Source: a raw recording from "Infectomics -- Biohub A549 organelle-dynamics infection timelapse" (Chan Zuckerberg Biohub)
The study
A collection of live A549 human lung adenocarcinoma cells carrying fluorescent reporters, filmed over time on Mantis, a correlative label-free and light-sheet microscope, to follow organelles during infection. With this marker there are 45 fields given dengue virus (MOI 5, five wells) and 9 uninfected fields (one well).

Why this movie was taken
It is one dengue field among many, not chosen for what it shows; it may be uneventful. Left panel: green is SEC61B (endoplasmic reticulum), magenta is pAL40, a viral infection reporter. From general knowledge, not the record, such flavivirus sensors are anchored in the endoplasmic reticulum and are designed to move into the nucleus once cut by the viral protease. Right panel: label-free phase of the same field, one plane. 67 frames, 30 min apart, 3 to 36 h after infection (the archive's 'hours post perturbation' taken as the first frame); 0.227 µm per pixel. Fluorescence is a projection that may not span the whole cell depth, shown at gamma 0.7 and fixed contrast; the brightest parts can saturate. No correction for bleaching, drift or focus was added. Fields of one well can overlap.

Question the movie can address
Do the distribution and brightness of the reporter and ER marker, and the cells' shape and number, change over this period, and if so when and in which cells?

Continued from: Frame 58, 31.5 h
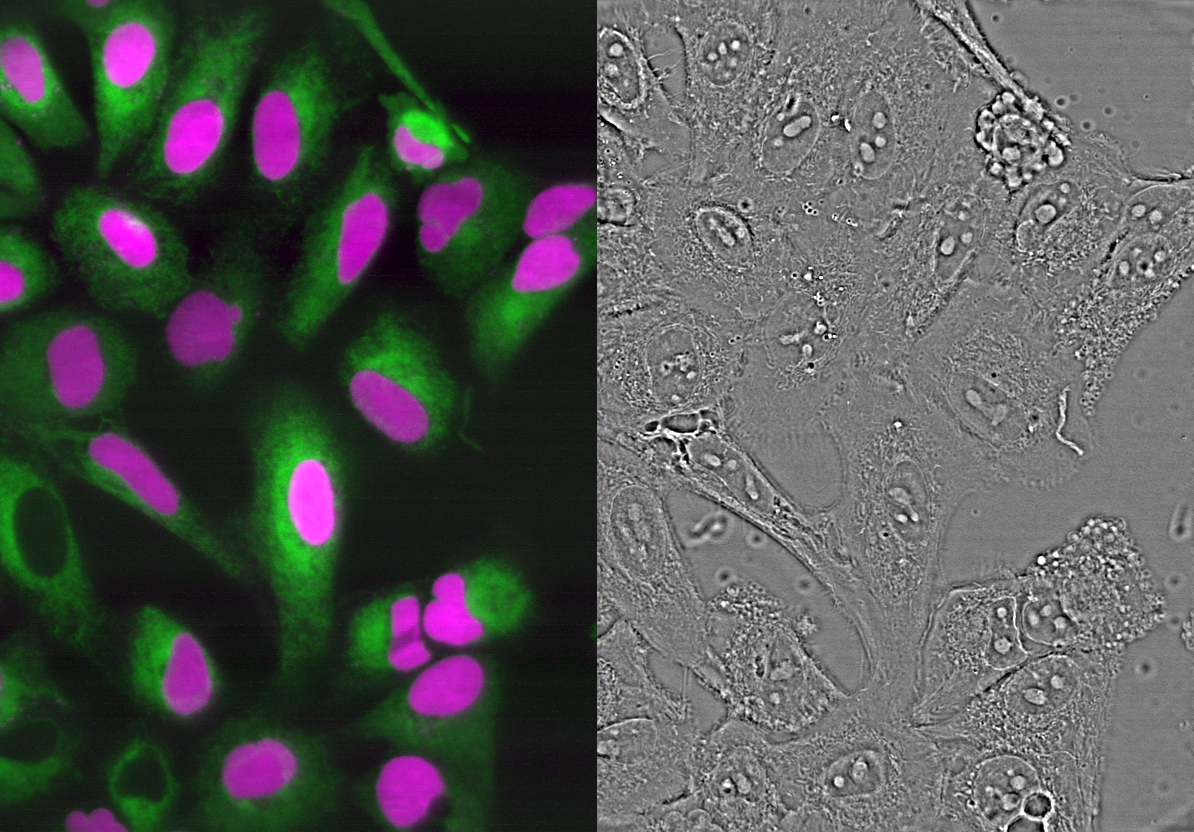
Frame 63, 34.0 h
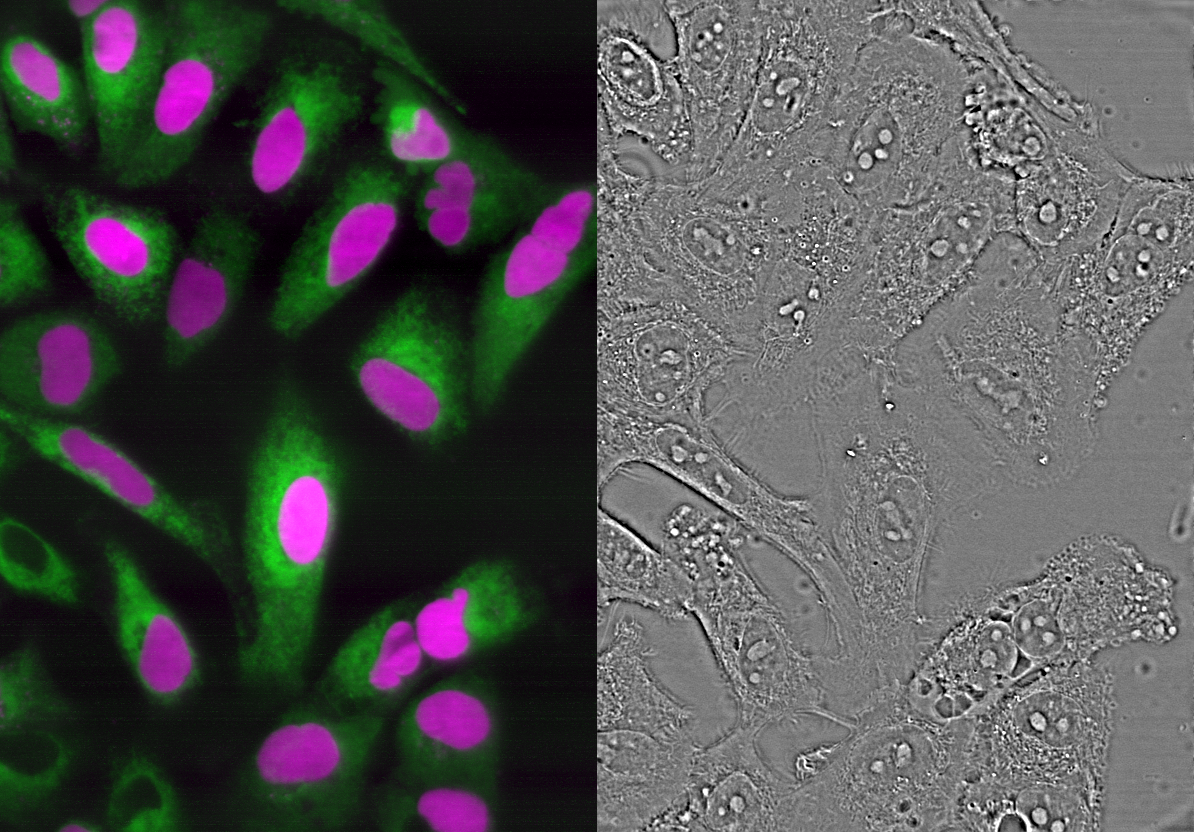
The large reporter-poor cell at the left margin divides, while other cells loosen and reshape their edges. Its nuclear outline is lost in phase by 32.5 h. By 33 h it has contracted around a mid-cell chromosome plate that excludes SEC61B, leaving retraction fibres. Two separate SEC61B bodies follow at 33.5 h, and at 34 h the daughter in view has a small, SEC61B-outlined nucleus, still without reporter. This comes about 29 h after its parent's division, against about 21 h for its sister, so cycle length varies widely within one lineage.

The beaded cell at the upper free edge partly recovers. Its blebs recede from part of the margin, and its nucleus reopens from a crescent to a broad heart shape by 33.5–34 h while keeping pAL40. That weakens my reading of worsening injury at 31.5 h and favours prolonged contraction, though some blebs and dense ER remain.

The dividing cell's neighbour ruffles or blebs all over at 32.5–33 h, then elongates into the vacated space with vacuoles at its advancing end. The left-central cell loses its vacuoles by 33.5 h, again favouring transient macropinosomes, while new ones fill the end of a cell in the open-area cluster. Nuclear pAL40 keeps fading slowly, by about another tenth, but stays confined even in lobed nuclei.

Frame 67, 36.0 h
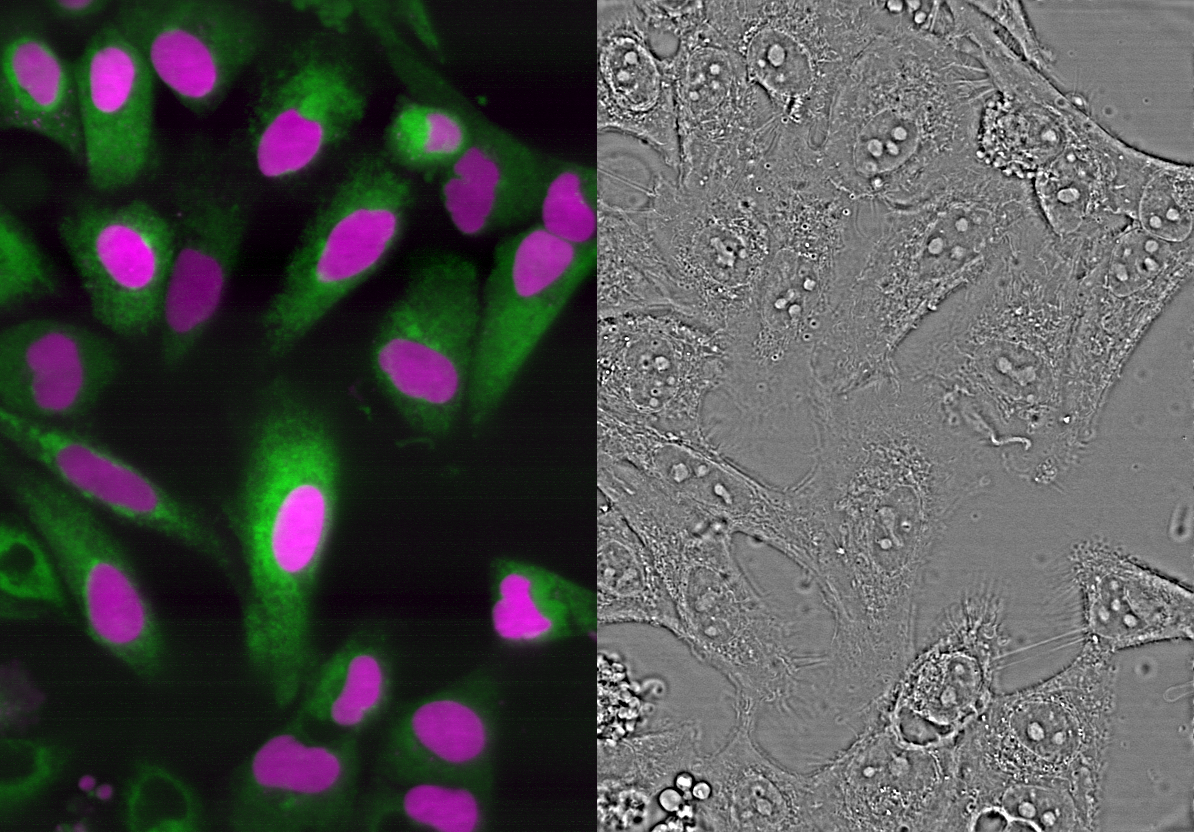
The open-area cluster breaks apart as its cells pull away from one another. The two neighbours are still joined at 35 h. By 35.5 h they have separated, leaving thin retraction fibres between them. One contracts into a compact cell, probably through actomyosin tension, and loses most of its vacuoles, keeping one large one. The vacuolated cell at the left also clears its advancing end by 35 h and respreads, again favouring transient macropinosomes.

The first clear apoptotic-looking bodies appear by 35.5 h at the lower edge, as blebbed clusters with several small pAL40-filled spheres beside the reporter-poor cells. They lie where a reporter-positive nucleus sat at the field edge until 35 h and is then gone, so that resident cell has probably died within half an hour. By 36 h a reporter-positive cell at the left margin is a heavily blebbed mass, its SEC61B faded and its pAL40 faint and diffuse. It may be dying too, though rounding for division is not excluded. A viral cause is not established for either.

The beaded cell's nucleus compacts again beside dense SEC61B, so the recovery I described at 34 h did not last. Most other cells keep nuclear pAL40, fading by a further 15% or so, and spread ER: a reporter signal that rose mainly between about 8 and 20 h ends without widespread death or ER collapse.

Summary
These A549 cells carry SEC61B on the ER, where dengue translates its proteins, and pAL40, expected to enter the nucleus once the viral protease cuts it. At 3 h the cells were spread, with pAL40 mainly in cytoplasmic puncta and only a faint nuclear haze. Nuclear pAL40 rose from about 8 h, most steeply in two neighbours by 10 h, filled most reporter-expressing nuclei by about 16 h and kept climbing to about 20 h. It was then roughly level to 28 h, apart from saturated nuclei, and fell by about 30% by 36 h. Uninfected cells' reporter dims as well, though usually less, so bleaching or dilution probably contributes.

The cells kept dividing and crawling. Dividing cells released pAL40 into the cytoplasm, and daughters concentrated it again within about 30–60 min (14–17 h; 20.5–21.5 h). One reporter-poor lineage stayed dark through two rounds of division. Several cells formed and cleared vacuoles, probably macropinosomes. One cell stayed contracted and blebbing from about 25 h. At 35.5 h a reporter-positive cell at the field edge broke into apoptotic-looking bodies, yet most cells remained attached, with ER still spread through the cytoplasm.

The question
The movie answers this largely for the reporter. pAL40 clearly moves from the cytoplasm to the nucleus: compare 3 h with 15.5 h, with the rise beginning around 8 h and its timing differing between cells. The diffuse cytoplasmic pool falls about fivefold by 21 h. It occurs in nearly all reporter-expressing cells, but not in the reporter-poor lineage, whose infection cannot be judged. Three uninfected fields show no such nuclear filling through 36 h, and keep about 60–85% of the cytoplasmic pool at 21 h, while a dengue field from another well behaves like this one. Viral cleavage is therefore well supported, and a similar reporter began to translocate about 8 h after dengue infection (PMC9640912); a protease inhibitor would still be the direct test. SEC61B brightness per cell roughly halves from 3 to 36 h, but equally in uninfected fields, so spreading or bleaching rather than dengue explains it; there is no general collapse. Cell number in the field rises through division and migration. Shapes change through mitosis, motility and ruffling, and none can be assigned to dengue.

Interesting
1. Cells with strong nuclear pAL40 still divide, and mitosis briefly erases their nuclear signal (20.5 h). I am confident of both. Infection probably tolerates cycling, while snapshots could miscall mitotic cells as negative. Chromatin and cell-cycle reporters, viral RNA staining and division rates scored against uninfected wells would test this.

2. Visible puncta decline as nuclear signal rises (3 to 15.5 h), but they decline about as fast in uninfected fields, so they are probably not the store being cut. The diffuse cytoplasmic pool, which falls far more with virus, is the better candidate. Puncta may be aggregates or lysosomal reporter lost by turnover, dilution or bleaching. Lysosome markers, a protease inhibitor and a cleavage-dead reporter could separate these.

3. Interphase nuclei fold into hearts and lobes, then often smooth again, without visibly leaking pAL40 (21.5–29.5 h; lobed at 28 h). Uninfected nuclei fold in the same way, so dengue is not required; cytoskeletal forces on compliant nuclei are likely. Large vacuole clusters are more intriguing: late ones (26–34 h) appear in this and another dengue field but were not found in the three uninfected fields, which show mainly isolated or early vacuoles. That is too few fields to conclude. Lamin and actin imaging, a fluid-uptake tracer and scoring of all wells would test both.

